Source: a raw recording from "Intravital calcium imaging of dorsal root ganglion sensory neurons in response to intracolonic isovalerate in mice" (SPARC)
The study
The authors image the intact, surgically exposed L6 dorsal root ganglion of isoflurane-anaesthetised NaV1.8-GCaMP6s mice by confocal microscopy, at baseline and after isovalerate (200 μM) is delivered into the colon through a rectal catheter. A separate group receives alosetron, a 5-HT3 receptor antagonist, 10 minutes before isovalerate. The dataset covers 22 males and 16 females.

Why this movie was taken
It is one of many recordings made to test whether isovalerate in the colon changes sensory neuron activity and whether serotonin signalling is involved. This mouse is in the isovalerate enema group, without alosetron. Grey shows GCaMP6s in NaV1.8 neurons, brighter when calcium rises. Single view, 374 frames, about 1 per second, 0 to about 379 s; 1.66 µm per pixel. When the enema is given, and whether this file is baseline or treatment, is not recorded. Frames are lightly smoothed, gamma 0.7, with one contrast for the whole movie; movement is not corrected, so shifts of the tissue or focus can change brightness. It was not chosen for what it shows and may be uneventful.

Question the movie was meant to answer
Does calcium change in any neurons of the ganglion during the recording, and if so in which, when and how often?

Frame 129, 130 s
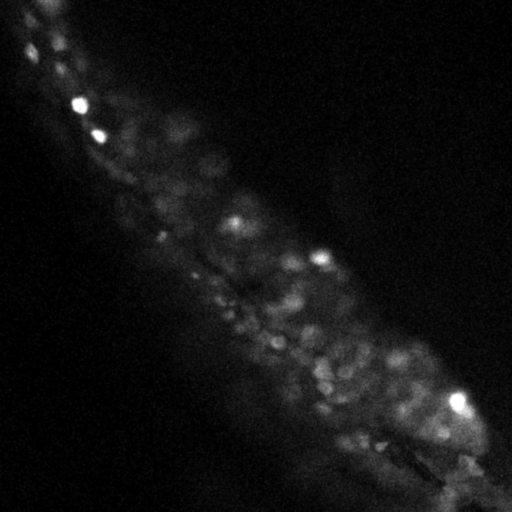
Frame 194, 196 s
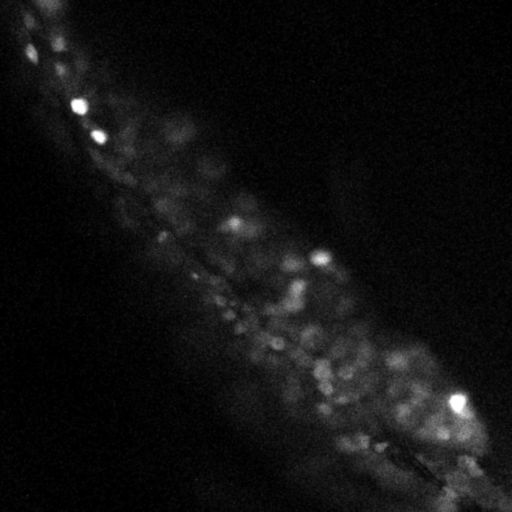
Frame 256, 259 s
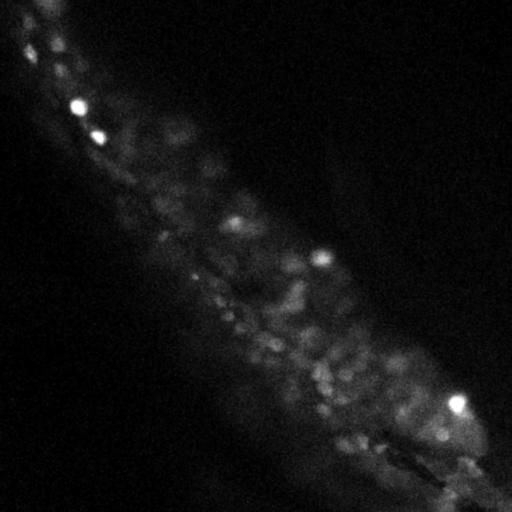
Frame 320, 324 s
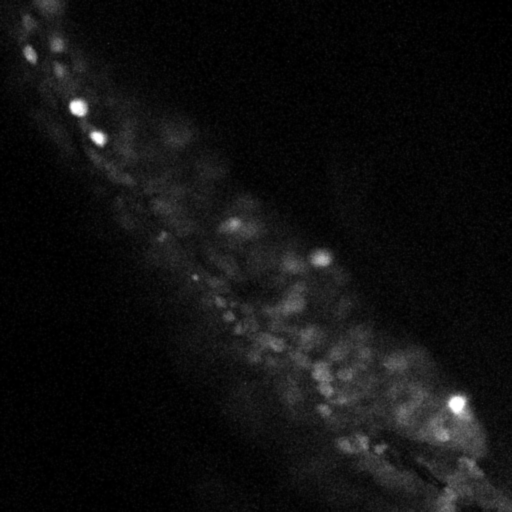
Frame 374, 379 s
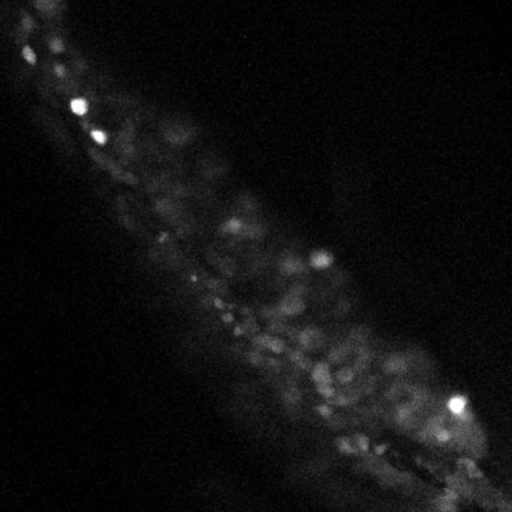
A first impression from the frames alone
A quiet neuron switches into repeated bursting after the volley and continues to the end. Seen: the cell is barely visible through 97 s, visible above its neighbour at 108 and 119 s, low at 129–130 s, strong at 140–196 s, then raised again in later episodes (for example 227 and 314 s) and low between them. Its touching neighbour does not follow, which argues against focus drift. Known: steep rise and slow fall of GCaMP6s report spike-driven calcium entry and clearance. Inference: a lasting change from silent to intermittently active, either an afferent that gained a slow input or sensitisation, or a soma that began bursting spontaneously. Peaks are tens of seconds apart and irregular.

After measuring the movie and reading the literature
One silent sensory neuron starts a calcium bout
One nerve cell in a living mouse's sensory ganglion is flat for about 105 seconds, then produces 11 to 14 calcium surges that thin out towards the end, and it is active again in the same mouse's other recording, but nothing recorded says what started it.

First, what could not be tested: the cause. Enema time, recording order, organ pressure, labelling and a baseline file are all missing. A test for shared drive in this mouse came out essentially negative.

What is seen is one cell, 1 of 17 detections in this movie. In the living L6 ganglion a mid-field neuron is flat for 103 frames, first rises at frame 104, and then gives 11 to 14 surges, 7 to 46 s apart. Residual variation before onset is 0.44 units against a later peak of 108, so comparable earlier surges would have been obvious.

Processing could not have made this. The movie is a single plane, lightly smoothed, with no projection, and every frame is kept; onset is the same frame in the unregistered data. Three adjacent cells carry 4-7% of its fluctuation, sharpness is constant, and no frames repeat. Surges rise in 1-3 frames and decay over about eight. Spiking is inferred.

Two parts of the claim must be narrowed. The activity is a bout: raised in nearly 90% of frames between 163 and 270, then 28%, although general dimming explains some of the shrinkage. And 'after the volley' is temporal only. Twelve cells, this one included, have first events in frames 70-110; only this one becomes nearly continuously active, while 472,466 recurs. Its later surges match none of the other clearly active cells; a weak match with one cell that has no later events is probably movement.

In the mouse's second recording the cell is active from the first frame. That fits a lasting change, and equally an intermittently active afferent.

The strict switch recurs in 1 of 5 movies opened: two cells in an alosetron-treated male, silent for about 200 frames, starting seven frames apart and co-varying beyond chance, also after removing their surrounds. This suggests a common input in that mouse and speaks against a purely 5-HT3-dependent switch, though one mouse cannot decide. One movie has a weaker form; two lack it.

A changing peripheral input remains the best guess (about 0.5), with spontaneous intermittent firing close behind (0.35). Sensitisation is possible but not shown. The nearest opened paper, PMC6625980, already reports ongoing DRG surges under anaesthesia and increased activity after formalin. The presumed source paper could not be opened; a review gives 6.5% responders in males. What remains new is only the onset caught in three single cells of two mice.

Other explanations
1. Intermittent spontaneous activity of fibre or soma, unrelated to the volley; about 0.35, raised because the cell co-varies with no other clearly active cell.
For: ongoing DRG activity under anaesthesia is known (PMC6625980, 4.3%); recurrently active cells are common here.
Against: a 104-frame silence has probability 0.01-0.06 if event times were uniform, but that test is post hoc, uncorrected and ignores clustering, and Image2 has its own 72-frame gap.

2. Lasting sensitisation or serotonin-driven switch by isovalerate; about 0.1.
For: still active in Image2.
Against: the bout wanes, treatment time and recording order are unknown, and the strict switch also occurs in an alosetron-pretreated mouse.

3. Surgery, drying or laser injury; about 0.05. Not tested; no progressive calcium baseline rise is seen.

4. Focus or motion artefact, or spill-over from the neighbour; below 0.03. Against: flat neighbours, constant sharpness, footprint centred at 297,288, same onset without registration. A purely local change in depth of this one cell cannot be excluded in a single plane, but would not give fast-rise, slow-decay surges.

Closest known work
Nearest opened: PMC6625980, spontaneous GCaMP6s transients in 4.3% of anaesthetised and 14.1% of awake DRG neurons, and more activity after formalin. Same: ongoing somatic calcium surges, increased after a stimulus. Different: somatic stimulus, L4, no colon. Left as new: only a within-recording onset caught in single L6 cells (1 here, 2 in an alosetron mouse).

PMC13257258 (opened): review of the presumed source paper. Same preparation and recruitment by isovalerate; gives percentages, not a time course.

PMC11017743 (opened): spontaneous GCaMP6s transients in L4 DRG in inflammation, silenced by lidocaine on the nerve, so the source can be peripheral. No within-recording switch in the passages read.

PMC12140901 (opened): sporadic clustered firing of adjacent DRG neurons after nerve injury. Differs: here adjacent cells stay flat.

PMC5117853 (opened): silent afferents gaining mechanical sensitivity after inflammatory soup. Differs: response to probes, not ongoing surges.

PMC6513768 (opened): colorectal afferents recorded optically ex vivo; the passages returned had nothing on delayed ongoing activity.

PMC6529466 (not opened, abstract): rapid spontaneous activity in uninjured DRG after nerve transection.

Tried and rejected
The rolling-percentile detector missed the first events because sustained activity lifted its baseline; replaced by asymmetric-baseline detection and raw traces. The variance change-point (frame 81) disagrees with frame 104; it is smeared early by the 25-frame filter. Several 'late-start' cells of a check failed on raw traces (7_1_192 at 420,372 has small events from about frame 25). Gamma and lognormal gap probabilities assume stationary independent intervals and are not used. Shared drive in the main mouse was tested against 12 cells in the main movie and 6 in Image2: one weak match (394,362, r 0.32, no later events of its own), otherwise none. The average-event measurement failed once on an array length and was rerun.

